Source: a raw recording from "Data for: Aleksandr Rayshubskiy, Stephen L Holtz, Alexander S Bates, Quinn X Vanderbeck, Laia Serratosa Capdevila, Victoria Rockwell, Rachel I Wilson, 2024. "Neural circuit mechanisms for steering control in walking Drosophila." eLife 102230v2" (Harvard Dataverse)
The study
The authors study neural circuits for steering in walking Drosophila. This deposit holds 177 two-photon trials of the central complex, from four experimental and four control flies.

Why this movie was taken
It is one trial of that collection, not chosen for what it shows. Experimental fly 17, trial 10; living fly, inferred to be tethered on a ball. File labels suggest GCaMP6f (brighter when calcium rises) in E-PG compass neurons and the ATP-gated channel P2X2 in P-EN1 neurons, so that puffs (presumably ATP) would activate P-EN1; controls lack the P-EN1 driver. Top: green, inferred GCaMP6f; magenta, red detector, source unknown. Bottom: green dF/F of the same field, black-red-yellow-white for 0 to 3.8; F is each pixel's 20th percentile. Inferred puffs at 2.6, 12.9, 21.0, 28.9, 41.4, 48.0 and 59.6 s; substance, dose and site not recorded. 250 frames, 0.2421 s each, 0 to 60.5 s. Each frame averages 3 volumes of 16 planes, so depths overlap; smoothed, no motion correction, so brain movement can change dF/F. The neuropil is not named and may extend out of the field; scale and orientation unknown. Walking is not shown.

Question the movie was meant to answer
Where is calcium signal in the labelled neurons over the minute, and does it change in place or strength around the puffs?

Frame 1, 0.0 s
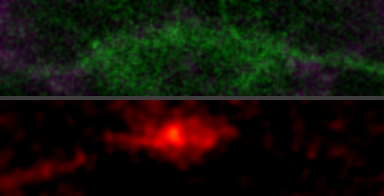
The system is the fly's heading compass. E-PG neurons each have dendrites in one wedge of the ring-shaped ellipsoid body and send axons to the protocerebral bridge and gall. In other work, local excitation and broad inhibition confine their activity to one "bump" in the ellipsoid body, whose position tracks heading. P-EN1 neurons combine this heading signal with turning signals in the bridge, then project back to the ellipsoid body with an offset, pushing the bump around when the fly turns. Here P2X2, a cation channel, should let puffed ATP depolarise P-EN1 directly, testing whether that drive relocates the E-PG bump without a real turn.

Now, 2.6 s before the first inferred puff, the compass appears to hold one dominant bump. GCaMP6f outlines a broad arch of neurites with a dimmer centre, perhaps the ellipsoid body seen obliquely, though the neuropil is unconfirmed. Calcium is raised mainly near the middle of the arch, with a moderate peak and weaker flanks, while most of the arch is near its own baseline. A fainter rise along a process at one side may be axonal activity or brain movement. One frame cannot show whether the bump is stable, and the fly's heading is unknown.

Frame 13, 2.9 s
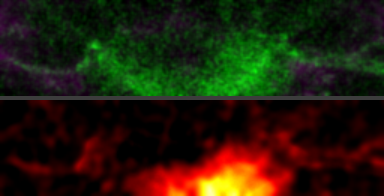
The E-PG bump relocates twice. Before the puff, calcium leaves the top of the arch within 0.5 s and reappears on one flank, strengthening there until 2.4 s. The compass was therefore already mobile without stimulation, perhaps because the fly turned, so the opening bump was not a stable resting position.

By 2.9 s, about 0.3 s after the inferred puff, that flank has dimmed and calcium is much higher across the lower part of the neuropil, peaking toward the opposite flank and running out of the field. The lower arc it lights supports a ring-like ellipsoid body whose lower edge is cut off. The timing fits ATP opening P2X2 in P-EN1, whose output excites a new set of E-PG wedges while shared inhibition silences the old ones. A puff-evoked turn could look the same. The bright spot at the arch's shoulder stays in place, so brain movement alone is unlikely to explain the shift, though the peak's height at the dim edge is less certain.

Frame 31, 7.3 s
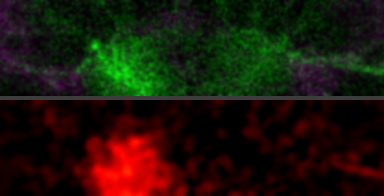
The puff-associated E-PG response peaks, collapses in stages, and the bump then travels back to the flank it held just before the puff. At 3.4 s calcium along the far flank and lower arc exceeds the top of the dF/F scale. By 3.9 to 4.1 s its centre has slid into the lower arc, with the lower original flank moderately active, and by 4.4 s most of the rise is gone. That suggests P-EN1 drive ended quickly, probably as ATP dispersed. Processes on both sides brighten with the burst, as axons of active E-PG neurons would.

A moderate bump outlasts the burst on the far flank at 5.1 s, as expected if recurrent excitation holds the new position, then fades almost to baseline by 6.3 s. At 6.8 s a weak glow spans both lower flanks and the lower arc between them; 0.25 s later it is strongest on the lower original flank, and by 7.3 s it fills that flank while the far one is near baseline. This order fits a weak bump moving back through the lower arc, although the ring's lower edge is hidden and a handover between sites remains possible. Sensory heading cues may have reclaimed the compass, or the fly may have turned.

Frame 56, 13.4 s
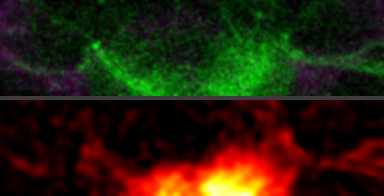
The compass holds its position weakly, rebuilds its bump, and the second puff then pulls that bump through the lower arc as the first did. The E-PG bump on the original flank strengthens until 8.3 s, climbing from its lower to its upper part, and nearly vanishes by 9.5 s with only faint calcium reaching toward the top of the arch. It partly recovers at 11.4 s, is near baseline at 12.2 s, and is already growing again at 12.6 s, before the inferred puff. Its amplitude therefore varies more than its position, perhaps with the fly's walking or turning, which we cannot see.

At 13.1 s the bump has run down into the lower arc and just reached the lower far flank. By 13.4 s, about 0.5 s after the puff, calcium is high along the lower arc and peaks toward the far flank, while the upper original flank is near baseline. This continuous path fits P-EN1 dragging the bump through neighbouring wedges. The repeat strengthens the case for puff-evoked drive over a chance turn. Both puffs met a bump on the same flank, so a fixed offset from the bump and ATP reaching the same P-EN1 cells remain indistinguishable. A second branch of the far-side process lights up with the burst, probably E-PG axons from the newly active wedges.

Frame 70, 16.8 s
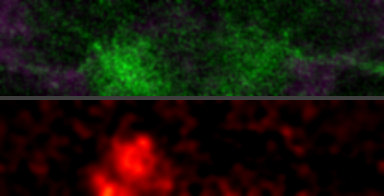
The E-PG compass turns the puff-evoked burst into a compact bump, moves it, then hands activity back to the original flank. Calcium in the lower arc toward the far flank peaks near 13.6 to 13.9 s and falls by 14.6 s, while the original flank stays near baseline, as expected if the new bump suppresses its competitor. Between 14.6 and 15.6 s the activity leaves the lower edge, climbs the far flank and brightens again higher up. By 16.0 s it reaches toward the top of the arch. Decaying GCaMP6f signal would fade in place, so E-PG neurons are still actively firing, probably through recurrent excitation, with a turn or lingering P-EN1 drive shifting the bump. The shoulder landmarks hardly move, so brain movement is an unlikely full explanation.

At 16.3 s the far flank and top fade together; by 16.5 s the original flank is active, and by 16.8 s the far one is silent. Because the bump was heading for the top when it dimmed, a quick passage over the top is the simplest route back, although that last step is not resolved and a handover to a competing site could look the same. Either way the compass again ends on its pre-puff flank, which favours a heading cue or a turn by the fly restoring it.

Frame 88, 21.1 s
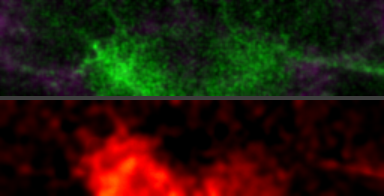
The E-PG bump nearly switches off, returns to its original flank, then spreads as the third puff begins. Calcium there falls by 17.5 s and is close to baseline at 19.0 s, with only a faint rise left near the top of the arch. The far flank gains no comparable bump, so this resembles low overall compass drive, perhaps in a quiet or still fly, more than a completed move. By 20.4 s, before the inferred puff, the original flank is strongly active again, consistent with a heading cue or renewed walking restoring it.

At 21.1 s, about 0.1 s after the puff, E-PG calcium extends through the lower arc to the lower far flank, while the original flank remains high. This may be early P-EN1 drive arriving before inhibition and GCaMP6f decay can clear the old bump. One side process brightened before the puff, so its signal is not purely puff-evoked. Again the puff met the same flank, leaving fixed offset and fixed target unresolved.

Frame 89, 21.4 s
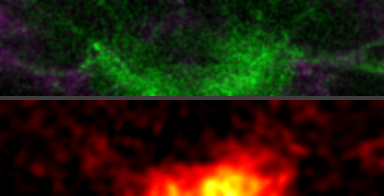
The puff-evoked drive wins over the old E-PG bump within one frame, about 0.24 s. Calcium on the upper original flank falls almost to baseline, while the lower arc and lower far flank rise to roughly two-thirds of the dF/F scale. The overlap at 21.1 s was therefore a transition: new wedges became active before the old ones went quiet, as expected if P-EN1 excites a new site and shared inhibition then shuts down its rival. Because activity bridges the lower arc, a rapid slide along the ring fits as well as a jump.

The original flank's drop is close to the limit of how fast GCaMP6f can dim, so firing there probably stopped abruptly. Brain movement may exaggerate it slightly, but the shoulder landmark shifts far less than the bump does. The branch of the far-side process that lit up during the second burst brightens again, consistent with axons of the same far-flank wedges being recruited. This third similar response further favours a puff effect over chance turns.

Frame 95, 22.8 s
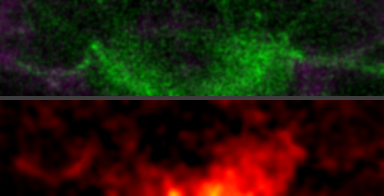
The E-PG burst narrows to one site, peaks and begins to collapse. Calcium in the lower arc and lower far flank climbs beyond the top of the dF/F scale by 21.9 s, about 0.9 s after the inferred puff, while the original flank stays near baseline. The first two bursts peaked about as long after their puffs, so this delay probably reflects ATP arrival, P-EN1 drive and GCaMP6f rise time, rather than a chance turn.

The peak then fades gradually until 22.6 s and drops sharply by 22.8 s, leaving moderate calcium from the lower arc up the far flank, with the lower original flank just starting to rise. This fits fading P-EN1 drive, with recurrent excitation perhaps holding what remains. Unlike after the second puff, the bump is not climbing the far flank; its leading edge lies in the lower arc. A far-shoulder process brightens with the burst and dims with it, possibly E-PG axons carrying the same activity.

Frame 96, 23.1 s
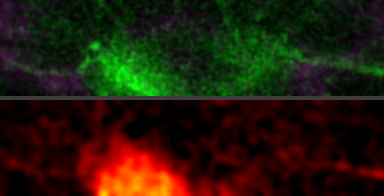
The E-PG bump crosses back to the original flank in about 0.24 s, abandoning the puff-driven site. Calcium on the lower original flank rises from slightly above baseline to roughly two-thirds of the dF/F scale, while the far flank falls almost to baseline. The lower arc between them is active in both frames and slightly stronger in the second, so the simplest path is a fast slide back through the lower arc, the reverse of the route in. The raw GCaMP6f signal shows the same exchange and the shoulder landmark stays put, so brain movement is unlikely to explain it.

After the first two puffs, both flanks weakened before the original one recovered. This return comes about 2 s after the puff, sooner and without a visible gap, as if a turn or a heading cue pulled on a bump that was still strong as P-EN1 drive faded. New excitation winning at the original flank while shared inhibition silences the far one would look similar at this frame rate. Any recurrent hold on the far flank was brief.

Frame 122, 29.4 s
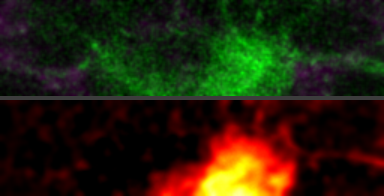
The fourth puff finds the E-PG compass in a different state, yet drives it to much the same place. After crossing the lower arc, the bump climbs the original flank until 23.6 s, then fades to a faint glow by 24.1 s. From 24.8 s weak activity wanders between the upper original flank and the top of the arch, briefly touching the upper far flank at 28.4 s, probably as heading drifts or turns. At 28.9 s, as the inferred puff arrives, it lies on the upper original flank and top, well above where the earlier puffs met the bump.

By 29.2 s the original flank is silent and the far flank already moderately active, without first filling the lower original flank. At 29.4 s, about 0.5 s after the puff, E-PG calcium is intense through the lower arc and far flank, while the top is near baseline. A fixed offset should have moved the landing site along with the bump, so this favours ATP reaching the same P-EN1 cells and imposing a roughly fixed target. The evidence is modest: the starting bump was weak and broad, and the first response sits somewhat higher on the far flank than before. A turn already under way could also have helped.

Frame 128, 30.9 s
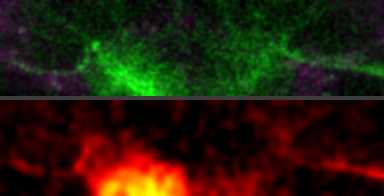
The puff-driven E-PG burst peaks, then slides through the lower arc onto the lower original flank. Calcium in the lower far flank tops out at 29.6 to 29.9 s, 0.7 to 1.0 s after the inferred puff, close to the earlier delays. By 30.4 s it has dimmed from the upper part down, leaving the lower edge most active. At 30.6 s the two lower flanks are about equally and moderately active; by 30.9 s the original one is strong and the far one much weaker. The lower arc stays active throughout, so a bump moving through neighbouring wedges fits better than a switch between separate sites, although GCaMP6f decay could overlap with a new rise.

As after the third puff, the crossing takes place about 2 s after the puff and reverses the lower-arc route. This time the bump before the puff was weak and lay on the upper original flank and top, so activity has come back to the same side of the ring but not yet to the same place. A turn by the fly, a heading cue, or rotation continuing within the circuit could each carry it.

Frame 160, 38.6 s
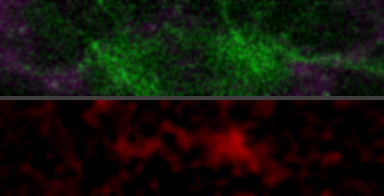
The E-PG bump keeps moving after the puff-driven burst, then loses strength and becomes a faint, wandering signal. By 32.1 s, about 3 s after the puff, calcium has climbed from the lower edge to the middle of the original flank and reaches its highest level there, while the far flank is near baseline. Fresh activity higher up means new wedges are firing, favouring continued rotation up this flank, as after the first and third puffs.

The bump weakens in place by 33.5 s and is barely detectable at 34.7 s. From 35.2 s faint calcium flickers between the top of the arch and the upper far flank, strongest near 36.7 s and still weak there at 38.6 s, without settling. In other work E-PG bump amplitude varies with rotational velocity and is higher when flies are more active (PMC5440168), so the fly has probably slowed or stopped. The far-side process dims along with the bump, consistent with axonal activity, though movement remains possible.

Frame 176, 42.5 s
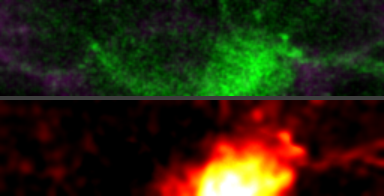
The E-PG bump wanders weakly around the top of the arch, reaches the original flank, nearly dies out, and is then rebuilt by the fifth puff. Weak calcium alternates between the top and the upper far flank until 40.1 s, appears on the upper original flank at 40.3 s, and forms a moderate bump there at 40.6 s. This could be a shift through neighbouring wedges with a turn, but the signal is too faint and irregular to trace. By 41.3 s only a faint rise remains.

At 41.8 s, about 0.4 s after the inferred puff, far-flank E-PG calcium reaches about half the dF/F scale; by 42.5 s it exceeds the scale at the lower edge, while the original flank is near baseline. The far flank lights up directly, without a bump first sliding down the original flank. So a strong burst does not need a strong bump beforehand, which fits ATP imposing a roughly fixed target through P-EN1. The faint rise before this puff, like that before the fourth, lay high on the original flank, yet the landing site is unchanged. Far-shoulder processes and the upper far branch brighten with the burst, as axons of those wedges would.

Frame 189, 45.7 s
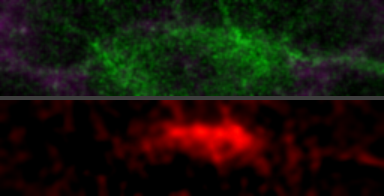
The E-PG compass converts the fifth burst into a bump that travels up the far flank and toward the top of the arch. By 43.0 s calcium has fallen back to the lower edge and spread slightly toward the original flank, but by 43.5 s the far flank is moderately active again. Activity leaves the lower edge and lies in the upper far flank by 44.2 s, dips, then strengthens to about two-thirds of the dF/F scale at 45.0 s, about 3.5 s after the inferred puff. By 45.7 s it is weaker and spread across the top.

New firing in successive wedges explains this better than GCaMP6f decay, probably through recurrent excitation plus turning input. The second burst climbed the same way, whereas after the third and fourth puffs the bump left by the lower arc. The puff therefore seems to set the landing site but not the direction of departure, which the fly's own turning or a heading cue may decide. A return to the original flank is possible but not yet seen.

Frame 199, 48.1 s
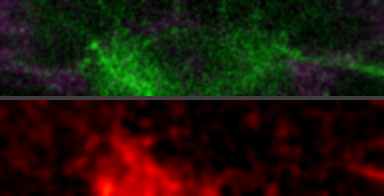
The E-PG bump completes its return to the original flank by travelling over the top of the arch, and the sixth puff begins just as it weakens. Calcium moves past the top while dimming at 46.2 s, reaches the upper original flank at 46.4 s and spreads down it by 46.9 s, peaking at roughly two-thirds of the dF/F scale near 47.4 s. With the climb after the fifth puff, this is an ordered sweep through neighbouring wedges in one direction, as P-EN1 turning input should produce. The returning bump is stronger than the one before that puff, perhaps because the fly is turning or walking more vigorously.

The bump is already declining at 47.6 s, before the inferred puff. At 48.1 s, about 0.1 s after it, the upper flank is much dimmer and moderate calcium runs into the lower arc. This resembles the early overlap after the third puff, but because the bump was already moving down the flank, continued rotation could explain it equally well. No far-flank response is visible yet.

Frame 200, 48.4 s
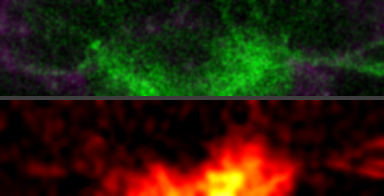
The sixth puff recruits the far-flank E-PG wedges within one frame, about 0.24 s. At 48.4 s, roughly 0.4 s after the inferred puff, calcium in the lower far flank has jumped from near baseline to around two-thirds or more of the dF/F scale, while the upper original flank has fallen almost to baseline. The lower original flank stays moderately active and joins the new site along the lower arc.

A bump simply rotating onward would be expected to advance as a compact peak. This broad, sudden gain, with the older activity persisting, looks more like P-EN1 drive added at a second site before inhibition and GCaMP6f decay clear the first. The ongoing sweep may have helped, since it was already heading this way. This bump sat low on the original flank, whereas the fourth and fifth puffs met faint activity high on it, yet all three land in much the same place, which favours a fixed target. Raw GCaMP6f brightens too and the shoulder landmark barely moves, and the upper branch of the far-side process brightens with the flank, so calcium rather than brain movement explains most of the rise.

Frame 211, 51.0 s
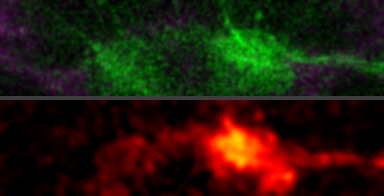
The E-PG compass again turns a puff-driven burst into a bump that climbs the far flank. Calcium at the lower edge exceeds the dF/F scale by 48.8 s, about 0.8 s after the inferred puff, as the older activity on the lower original flank recedes, consistent with inhibition suppressing the rival. The burst fades slowly until 49.6 s. By 50.5 s it has left the lower edge and brightened as a compact bump higher up, so new wedges are firing rather than GCaMP6f simply decaying.

By 51.0 s the bump weakens, and faint calcium reaches over the top toward the original flank. This route and timing resemble those after the fifth puff, and the direction continues the sweep before the puff, so ongoing turning input probably carries the bump onward. Different fine processes brighten early and late, perhaps axons of successively recruited E-PG neurons. Brain movement could also swap them, and may contribute to the smaller second peak at the flank's outer edge.

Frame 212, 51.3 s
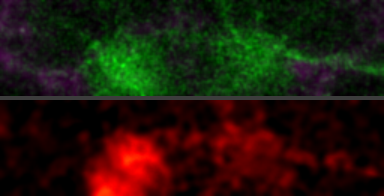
The E-PG compass moves its activity from the far flank to the original flank within about 0.24 s, some 3.3 s after the sixth puff. Calcium on the original flank climbs from a faint rise to between a third and a half of the dF/F scale, strongest at its lower edge, while the far flank falls from well above that to a weak residue.

At 51.0 s the bump had already climbed the far flank and faint calcium bridged the top to the original flank; some of that bridge remains now, while the lower arc is almost silent. A fast passage over the top, like the one that could be followed after the fifth puff, is therefore the simplest reading. It is not proved: the gain appears along the whole flank rather than at its upper end first, so new excitation winning on the other side while shared inhibition silences the old site remains possible. A slide through the lower arc, as after the third and fourth puffs, is unlikely. Raw GCaMP6f shows the same exchange, but the far flank dims about as fast as the indicator allows.

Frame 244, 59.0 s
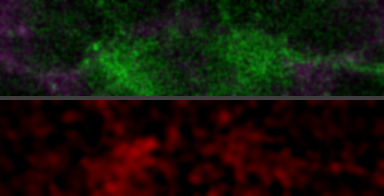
The E-PG compass returns to the original flank, then its bump waxes and wanes there before drifting weakly round the top. At 51.8 s a weak band still spans the top and upper original flank, tightening by 52.2 to 52.5 s into a compact peak on that flank while the far flank stays at baseline, as expected if recurrent excitation sharpens the winner and inhibition clears the loser. The bump then nearly vanishes at 53.2 s, recovers at 53.9 s, vanishes at 54.7 s, recovers at 55.9 s, and is gone by 56.9 s. Each recovery is in about the same place, so these wedges are re-excited in bouts about 2 s apart. Walking or turning in short bouts could do this, but we cannot see it.

Between 57.1 and 58.6 s weak activity moves from the upper far flank toward the top and back, forming a small bump on the upper far flank at 58.3 s. By 58.6 s both upper flanks are active, and at 59.0 s, 0.6 s before the seventh inferred puff, weak calcium is mainly on the original one. This looks like slow drift of a weak bump.

Activity has reached the original flank after all six puffs, by the lower arc or over the top, which partly revives a heading cue, preferred heading or corrective turn as the common cause.

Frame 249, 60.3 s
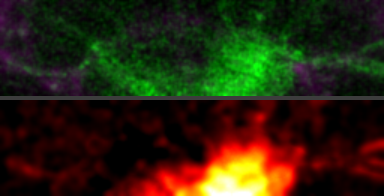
The seventh puff overturns an E-PG bump that was growing. Calcium on the original flank had already begun to tighten and rise by 59.5 s, just before the inferred puff, perhaps as the fly resumed moving, and forms a compact peak high on that flank at 59.8 s while the far flank stays near baseline. By 60.0 s, about 0.4 s after the puff, that peak has almost gone and moderate calcium fills the lower arc and far flank; by 60.3 s it reaches the top of the scale at the lower edge.

A strengthening bump should resist displacement, so its abrupt loss points to strong P-EN1 drive recruiting new wedges while shared inhibition silences the old ones. All seven puffs have now been followed within about half a second by far-flank activity, making chance turns unlikely, though a puff-evoked turn remains possible. The bump has been met low, midway and high on the original flank, and near the top, yet the burst always lands on the lower far flank. That favours ATP imposing a fixed target over a fixed offset, although the highest starts were weak. The upper branch of the far-side process brightens with the burst again, as axons from the same wedges would.

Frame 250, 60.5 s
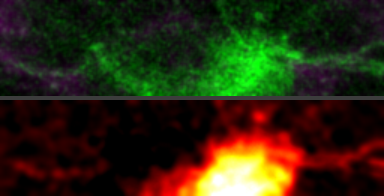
The E-PG burst concentrates on the far flank as the recording ends. Calcium at the lower edge now exceeds the dF/F scale over a wider area, and the rise spreads up the flank and out to its shoulder, while the lower arc toward the original flank recedes. Activity is therefore growing at the new site while its tail shrinks, as expected if P-EN1 is still driving these wedges and shared inhibition trims the rest. At about 0.9 s after the inferred puff, this matches the earlier delays to peak, but the peak itself may not have been reached.

The process leaving the far shoulder brightens along its length, including the upper branch that has lit up with earlier bursts, which fits axons carrying the same activity. The shoulder landmarks barely move, so movement alone cannot explain the burst. The movie stops before the decay, so it cannot show whether the bump would again reach the original flank, or by which route.

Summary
E-PG neurons form the fly's heading compass: in other work, local excitation and broad inhibition hold one calcium bump in the ring-shaped ellipsoid body, and P-EN1 neurons rotate it when the fly turns. Here the bump began near the top of the arch (0.0 s) but had moved to one flank, the "original" flank, before any puff. Each of seven inferred puffs was followed within about 0.5 s by strong calcium in the lower arc and far flank, as expected if ATP opens P2X2 in P-EN1. The six bursts seen in full peaked about 0.7 to 1.1 s after the puff. Activity then returned to the original flank 2 to 5 s after each puff, by one of two routes: back through the lower arc and up that flank (after puffs 3 and 4, probably 1), or up the far flank and over the top (clearly after puff 5, probably 2 and 6). Between puffs the bump also drifted, waxed and waned, nearly vanishing around 19.0, 34.7, 54.7 and 56.9 s. The last burst was still strong at 60.5 s.

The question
Partly answered. E-PG calcium usually forms one bump on the arch, most often on the original flank, and it changes in both place and strength around the puffs. The transition is caught at 13.1, 21.1 and 48.4 s, when activity spans the old site and the lower arc; 60.5 s shows a full far-flank burst with the original flank near baseline. The seven responses are not chance: shifting the puff times does not reproduce them. Trials from two other experimental flies (19 and 22) also show puff-locked responses at a consistent place. One control trial with an active bump (fly 02) shows none; another (fly 03) has no visible bump and is uninformative. This argues against a response to ATP or pressure alone, but without walking data or confirmed puff contents it cannot separate direct P-EN1 drive from a turn that P-EN1 evokes. The ring's lower edge is hidden. Brain movement is small, about one pixel, so it is unlikely to explain the bursts.

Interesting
1. The puff seems to impose a fixed target rather than a fixed offset. Bumps met low, midway and high on the original flank, and near the top (28.9 s), spread over about a quarter of the ring as seen here, were all replaced by a burst on the same narrow part of the lower far flank. The trial from fly 19 shows much the same. Confidence is moderate, because the highest starts were weak. Moving the pipette to other P-EN1 cells should move the target.

2. Activity reached the original flank after all six puffs that could be followed, but in opposite directions: through the lower arc at 30.4 to 32.6 s, over the top at 45.0 to 47.4 s. One explanation is that the fly turns to correct its displaced compass; after virtual rotations, flies typically make a corrective turn back to their previous heading (PMC10881393). A heading cue pulling the bump back is another. The return is clear, its cause uncertain. Tracking the ball, with and without a visual cue, would test this.

3. Bump strength can change with little change in position: on the original flank it nearly vanished and recovered repeatedly between 52.5 and 56.9 s. In other work E-PG bump amplitude varies with rotational velocity (PMC5440168), so compass drive may follow bouts of movement. The fluctuation is clear, the link a guess; correlate amplitude with ball speed, correcting for brain movement.

